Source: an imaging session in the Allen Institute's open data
# A repeated picture drives layer 2/3 during running and interrupts it at rest

The excitatory cells in this patch of mouse primary visual cortex were about equally active, on average, whether the animal ran or sat still. Yet they treated the same picture in nearly opposite ways. During running they were quiet between showings, and a repeated, familiar picture tripled their activity. At rest they were active on their own, and the picture began by cutting that activity almost in half. Leaving a picture out therefore produced no overall response in one state and a rise in activity in the other.

The mouse made this comparison possible by chance. She ran almost continuously for 27 minutes, then rested for most of the remaining time, breaking off for short runs, while the pictures kept their rhythm.

## The circuit and the experiment

Pyramidal cells in layer 2/3 combine visual input from layer 4 with input from their neighbours and from other areas, and send the result to higher visual cortex. Inhibitory cells govern how much gets through. Somatostatin cells inhibit the pyramidal dendrites, and VIP cells, which are active during running, inhibit the somatostatin cells. Neither type was recorded here, so every statement about inhibition below is an inference.

Two-photon imaging followed 487 excitatory cells, 175 µm deep, in a field of about 400 by 350 µm. The mouse was a 98-day-old female whose excitatory cells made the slow calcium indicator GCaMP6s. She had seen the same eight natural pictures in 13 earlier sessions of a task that rewards licking when the picture changes. This was her first passive session, with no reward to earn.

For an hour, a picture appeared for 0.25 s every 0.75 s, with grey in between. It changed 351 times and was omitted 194 times. Five minutes of grey screen came before and after, and ten showings of a 30-second film ended the session.

Activity is given as calcium transients per cell per minute. A transient is a clear jump in a cell's fluorescence beyond the glow of the surrounding axons and dendrites, called the neuropil. It probably marks a burst, so many single spikes go uncounted, and its timing only approximates that of the spikes. "Repeats" are fourth or later showings of a picture in a row. Bracketed ranges and shaded bands are 95% confidence intervals within this session.

## 1. Behavioural state reverses the early effect of a repeated picture

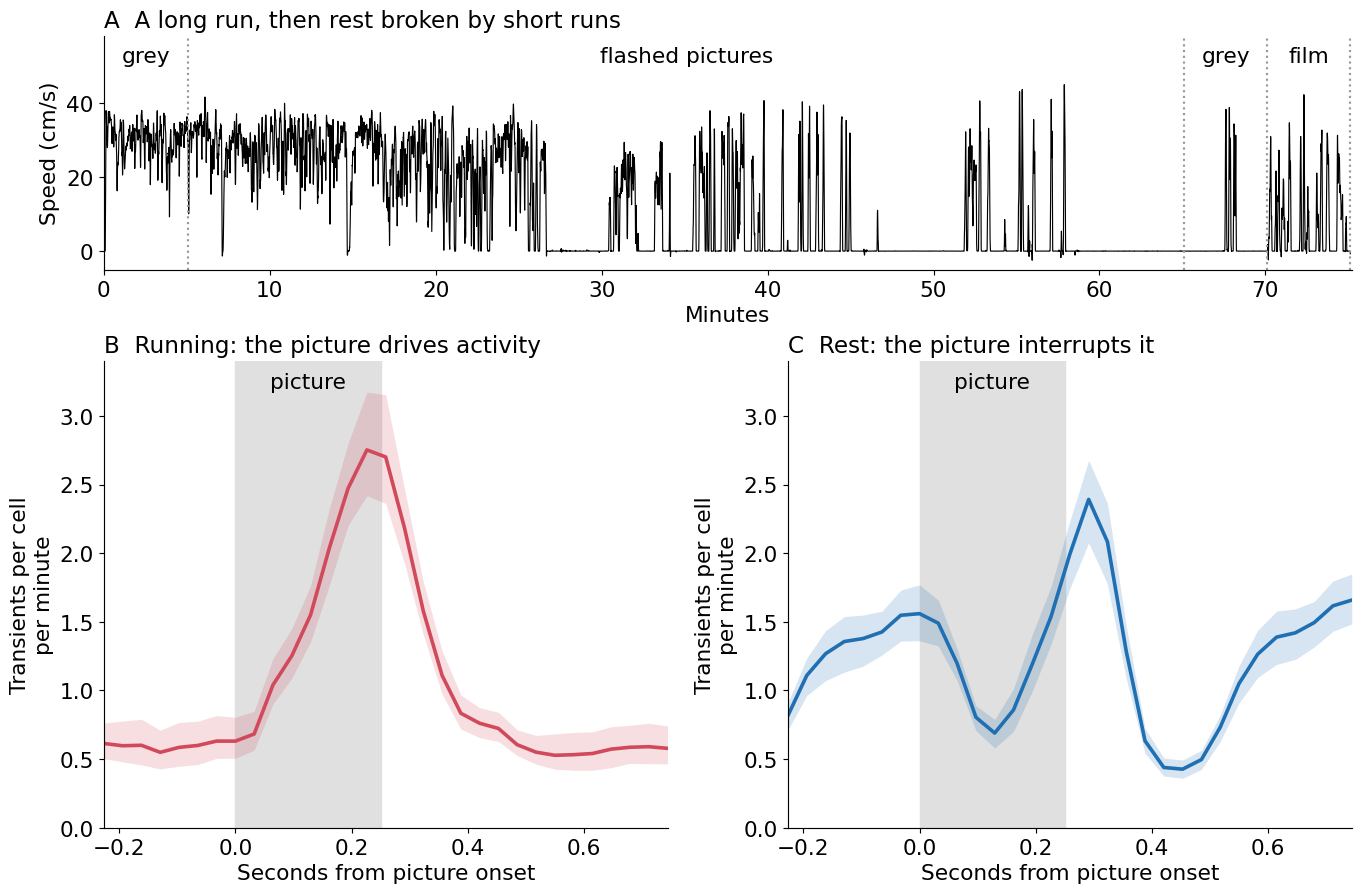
Over the hour of pictures, cells averaged 1.23 transients per minute during running, most of it in the long opening run, and 1.26 at rest. The difference lay in when those transients came.

During running (panel B, 1,553 repeats), cells idled at 0.61 just before the picture. They reached 1.82 between 0.1 and 0.2 s after its onset, and peaked near 2.8 as it ended.

At rest (panel C, 1,756 repeats), cells were already at 1.49 before the picture. Between 0.1 and 0.2 s they fell to 57% of that level (47–70%). They rose to a brief peak at 0.29 s, just after the picture disappeared, then fell again to 41% (37–47%) at around half a second. Seven of the eight pictures caused the first dip and all eight caused the second. The second dip was widespread, appearing in 82% of the 136 cells active enough to judge. The pictures rearranged resting activity without reducing it, for its average was no lower than on the closing grey screen.

Individual cells shifted the same way. During running, 162 cells were significantly more active in response to the picture than late in the grey gap, and 15 preferred the gap. At rest the counts were 68 and 44.

Running came mostly early in the session, but slow drift does not explain the reversal. In the short runs of the later period, the picture still raised early activity 1.75-fold, while in the rests between them it lowered it to 56%. Both dips remained when the eye was steadiest, and at rest the brain shifted sideways by less than 0.1 µm on average in time with the pictures.

The resting pattern took time to develop. Cells averaged only 0.7 transients per minute in the first 10 s after the mouse stopped, with no first dip, and 1.5 once she had been still for 30 s. Falling arousal may contribute: with the mouse still but her pupil wide, the first dip was shallower and uncertain.

Other work shows that running calms the spontaneous voltage fluctuations of visual cortical cells and makes their responses more reliable (discussed by Christensen and Pillow, 2022). Familiar stimuli also recruit somatostatin cells (Hayden and colleagues, 2021). A plausible reading is that a repeated picture excites a few cells and inhibits many. At rest there is background firing for that inhibition to remove, while sustained running lowers the background and strengthens the excitation. The peak at 0.29 s could be a response to the picture's disappearance or a rebound from inhibition. With only one picture duration, the two cannot be separated.

## 2. An omission lets the resting circuit recover and overshoot

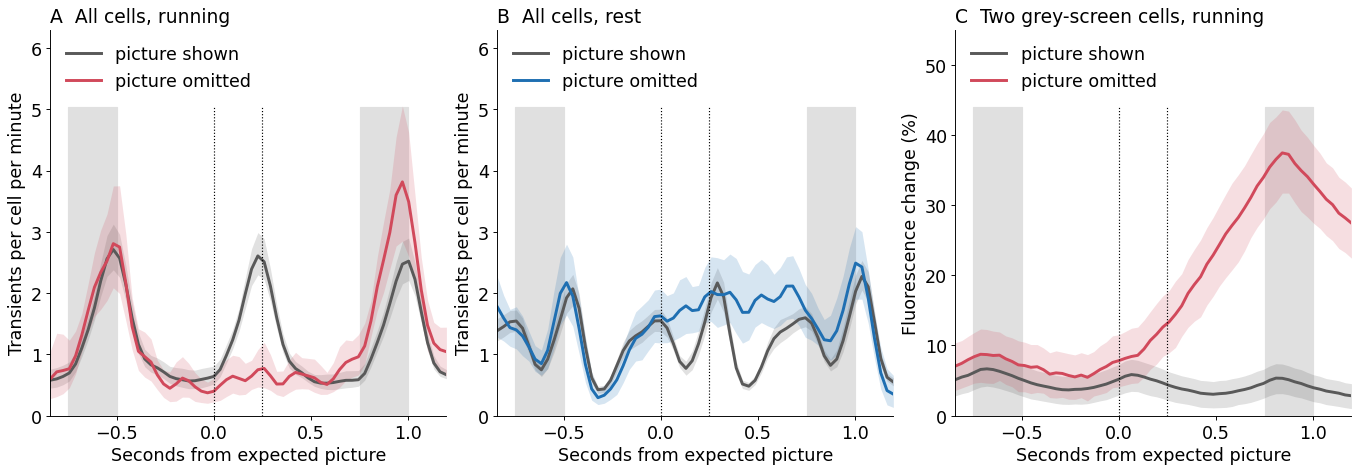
In the figure, grey bars mark pictures and dotted lines mark the slot in which one was due. During running, the population as a whole did not respond when the picture failed to come. Across 75 omissions it stayed at 0.63 transients per minute, its ordinary level between pictures.

At rest, the population was more active without the picture than with it. Across 112 omissions it averaged 1.88, against 1.15 over the same 0.6 s after a repeat, a factor of 1.64 (1.37–1.96). Thirty-seven cells showed this individually. The neuropil agreed, brightening by 2.7% during omissions at rest and dimming by 1.2% during running.

This could be read as a signal that a prediction had failed, but part of it looks like release from suppression. Simply holding the level reached before the picture was due would give about half the difference. Activity had already begun to recover by then, and it continued without a distinct peak. The cells that took part tended to be those active on the long grey screen at rest (rank correlation across cells 0.50), more than those driven by pictures during running (0.22). Activity was higher with a small or middling pupil, about 2.2, than with a wide one, 0.9. The pupil did not dilate afterwards.

The remainder is an overshoot. Activity during omissions stood 26% (6–48%) above the level just before a picture, and also exceeded the resting rate on the closing grey screen, 1.26. Measures that include slower, smaller rises in fluorescence put the overshoot at 50–100%. A rebound could add this excess, and so could an expectation signal.

In recordings pooled across mice performing this task, excitatory cells in primary visual cortex showed no overall omission response (Najafi and colleagues, 2025). The running cortex here matches that result, and the resting cortex departs from it.

## 3. Two cells are most active when there is nothing to see

While the mouse ran in front of the opening grey screen, nearly the whole population was silent, at 0.17 transients per minute. Two cells, 250 µm apart, produced 45 and 37 per minute. Between them they supplied half of all the transients in the field.

The pictures cut both cells to between 9 and 10 per minute, although the mouse kept running. At rest they gave only 1–3 per minute during the pictures, and recovered to 11–14 on the closing grey screen. The same two were the strongest omission responders during running (panel C above). They gave a transient on 41% and 35% of omissions, against 3% and 5% of repeats, and their fluorescence climbed until the next picture arrived. At rest they answered only 5% and 7% of omissions.

These cells resemble the suppressed-by-contrast neurons known in mouse visual cortex. They also resemble VIP cells, which familiar pictures suppress and which ramp up during omissions (Garrett and colleagues, 2020). They might be pyramidal cells that VIP activity frees unusually well, or rare inhibitory cells labelled by accident. In either case their omission response need not involve expectation, because they were very active on grey before the day's first picture.

## 4. A change restores the early response, even at rest

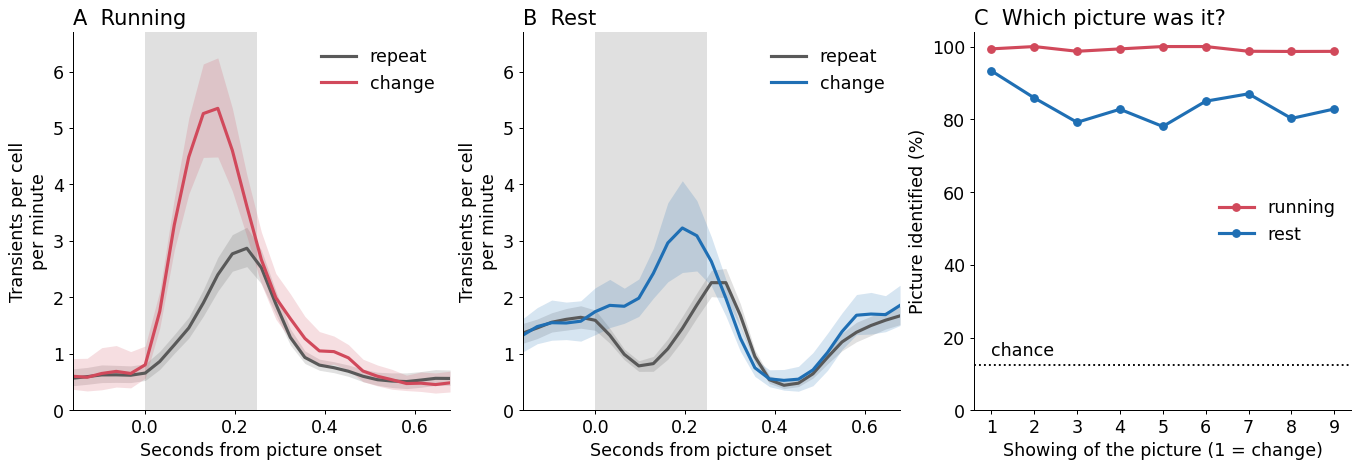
When the picture changed, cells were 2.6 times as active between 0.1 and 0.2 s as after a repeat. The factor was nearly the same during running (2.2–3.0, 162 changes) and at rest (2.1–3.3, 178 changes). Around 0.3 s, changes and repeats were indistinguishable, with ratios close to 1 in both states. At rest, a change abolished the first dip and left the second in place.

One showing was enough to remove this advantage. During running, the whole response fell from 3.4 transients per minute on the first showing to 1.6 on the second. At rest it fell from 2.2 to 1.2. Later showings brought no further decline.

The weaker responses still carried the picture's identity (panel C). On trials it had not been trained on, a linear readout of the fluorescence added by each showing named a newly changed picture 99% of the time during running and 93% at rest, where chance is 12.5%. For repeats it scored 98% during running and 82% at rest, and the same in the later part of the session. It fell to chance when the picture was omitted, so it was not reading the afterglow of earlier showings. Clear transients alone carried less: they identified 96% of changes and 76% of repeats during running, and 76% and 53% at rest.

The resting cortex thus reports pictures less reliably than the running cortex, but still identifies most repeats. The mouse registered the changes too. Without any reward, she briefly slowed by about 3 cm/s after them when running, and her pupil widened by about 1% when resting.

The likely mechanism is fast adaptation in the inputs specific to each picture, perhaps through synaptic depression. In support, during running the extra grey time of one omission raised the response to the unchanged picture 1.6-fold, close to the 1.8-fold effect of a change on the whole response. At rest, however, that recovery was small and uncertain (1.1-fold), so a longer-lasting process may also act there.

## 5. Runs begin with a surge that is higher after a long rest

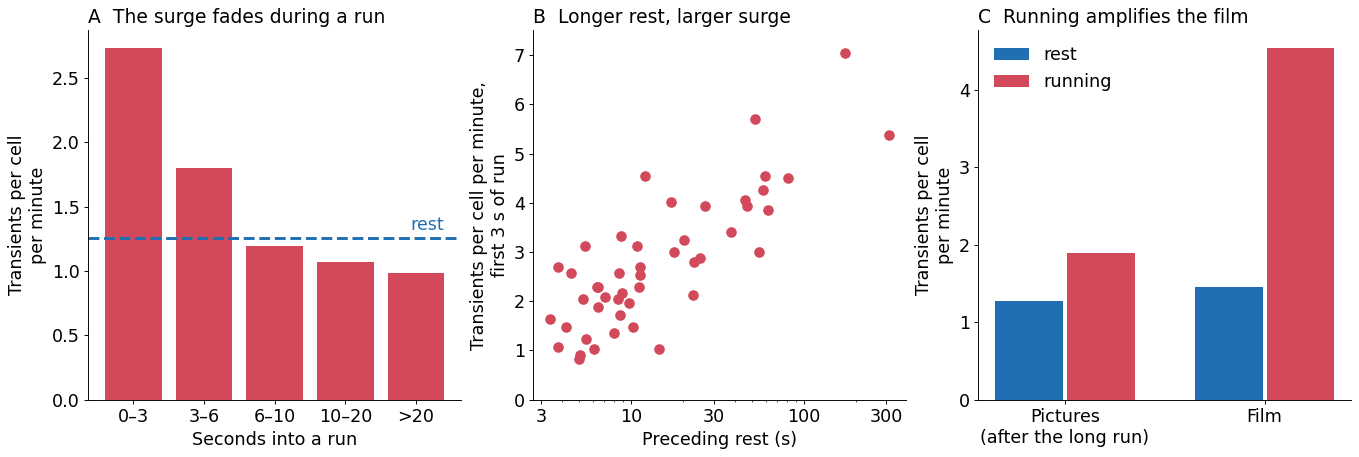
Steady running did not raise overall activity, but the start of a run brought a surge, beginning about half a second before the wheel turned. Cells averaged 2.7 transients per minute in the first 3 s of a run, 1.2 after 6–10 s, and 1.0 beyond 20 s (panel A). The surge faded while the mouse kept up her speed and her pupil stayed wide. It also faded within single runs, in 10 of the 11 that began from a pause and lasted over 20 s. The three starts on the closing grey screen averaged only about 1.1, so visual input probably contributes.

The level reached depended on how long she had been still (panel B). Across 47 starts, cells reached 1.9 after pauses shorter than 10 s and 4.5 after rests of at least 30 s. The rank correlation with rest length was 0.76, and remained 0.69 after allowing for speed, brain movement and time in the session. Much of this reflects the background that builds up during rest. Counting only the added activity, the correlation was 0.47, and the proportional rise, roughly twofold, did not grow with rest length.

Larger surges went with larger pupil dilations (0.68), but both followed long rests, and little of the link remained after allowing for rest length (0.2). Noradrenergic axons in cortex fire with rapid dilations, whereas cholinergic axons stay active throughout locomotion (Reimer and colleagues, 2016). One guess is that a brief noradrenergic pulse contributes to the surge, and sustained acetylcholine to the quiet, picture-driven state that follows. Alternatively, synapses may recover during rest and be depleted in the first seconds of a run. Either way, short runs make this circuit look excited by locomotion and long runs do not.

## 6. The film reveals a much larger capacity to respond

Cells that responded so sparingly to the trained pictures were capable of much more. During the film they produced 4.5 transients per minute while the mouse ran and 1.5 while she rested, a threefold difference (panel C above). During the later pictures, when her runs were also short, the figures were 1.9 and 1.3.

The running effect held when the same moments of the film were compared across showings. During running, the film's advantage over the pictures also held at matched pupil size (4.6 against 1.8) and in the first 3 s of a run (5.9 against 3.0). In all, 246 cells, half the population, followed the film reproducibly, including 96 whose clear transients showed no preference among the eight pictures.

Running therefore seems to amplify whatever visual drive is available, and well-learned, repeated pictures supply little. Familiar pictures are known to evoke less activity than novel ones in this task (Garrett and colleagues, 2020). The film also moves and has no grey gaps, so familiarity is only one candidate for the difference.

## 7. Cells keep a temporal order but have almost no spatial order

Strong responses were sparse. During running, a repeat was followed by a clear transient in about 5 of the 487 cells, and a change in about 9. The most active tenth of the cells supplied 45% of these transients. Although 203 cells (42%) distinguished among the pictures by their transients, the typical one answered its best picture on only 5% of showings. Just seven did so more than half the time. Weaker preferences were far more common: counting small fluorescence changes, which may include some neuropil, over 80% of cells distinguished the pictures.

At rest, 196 cells distinguished the pictures by their transients, and 105 qualified in both states. Of those, 53% kept the same favourite. That is far above chance, though below the roughly 70% agreement between two halves of the trials within one state. Shifts in gaze between running and rest may account for some of the turnover.

Cells differed consistently in when they responded. Among 130 well-driven cells, the middle 80% had mean response times between about 170 and 280 ms. Their order was highly reproducible between separate sets of running trials (rank correlation 0.86) and partly survived at rest (0.50). The earliest and latest thirds were boosted similarly by a change, 2.0-fold and 1.8-fold. The early response to a change therefore does not come from a special class of fast cells. Cells instead responded more often, and about 20 ms sooner. Their order probably reflects differing input strengths and time courses, and need not imply that one cell triggers the next.

Position predicted very little. Pairs shared a favourite picture 11–14% of the time at every distance, which is about chance. Cells within 50 µm had only slightly more similar preferences than cells over 200 µm apart, with correlations of 0.02 and −0.01. Shared trial-to-trial fluctuations were weak and nearly flat with distance, about 0.02 during running and 0.01 at rest, although removing the neuropil's glow also removes some activity that cells truly share. This fits the intermingled layout known in mouse visual cortex.

## What this session can and cannot say

These results come from one plane in one mouse on one day. Running, pupil size and gaze changed together, so "running" names a whole bodily state. The neuropil was bright and itself identified repeats well (95% running, 68% at rest), so some picture information attributed to cell bodies may come from their surroundings. The two dips and the omission effect appeared with both light and strong allowance for neuropil.

Within those limits, this layer has no single response to a familiar picture. While the animal runs, each showing stands out against a quiet background. At rest the cells still signal which picture is present, but each repeat also twice interrupts their own ongoing activity.

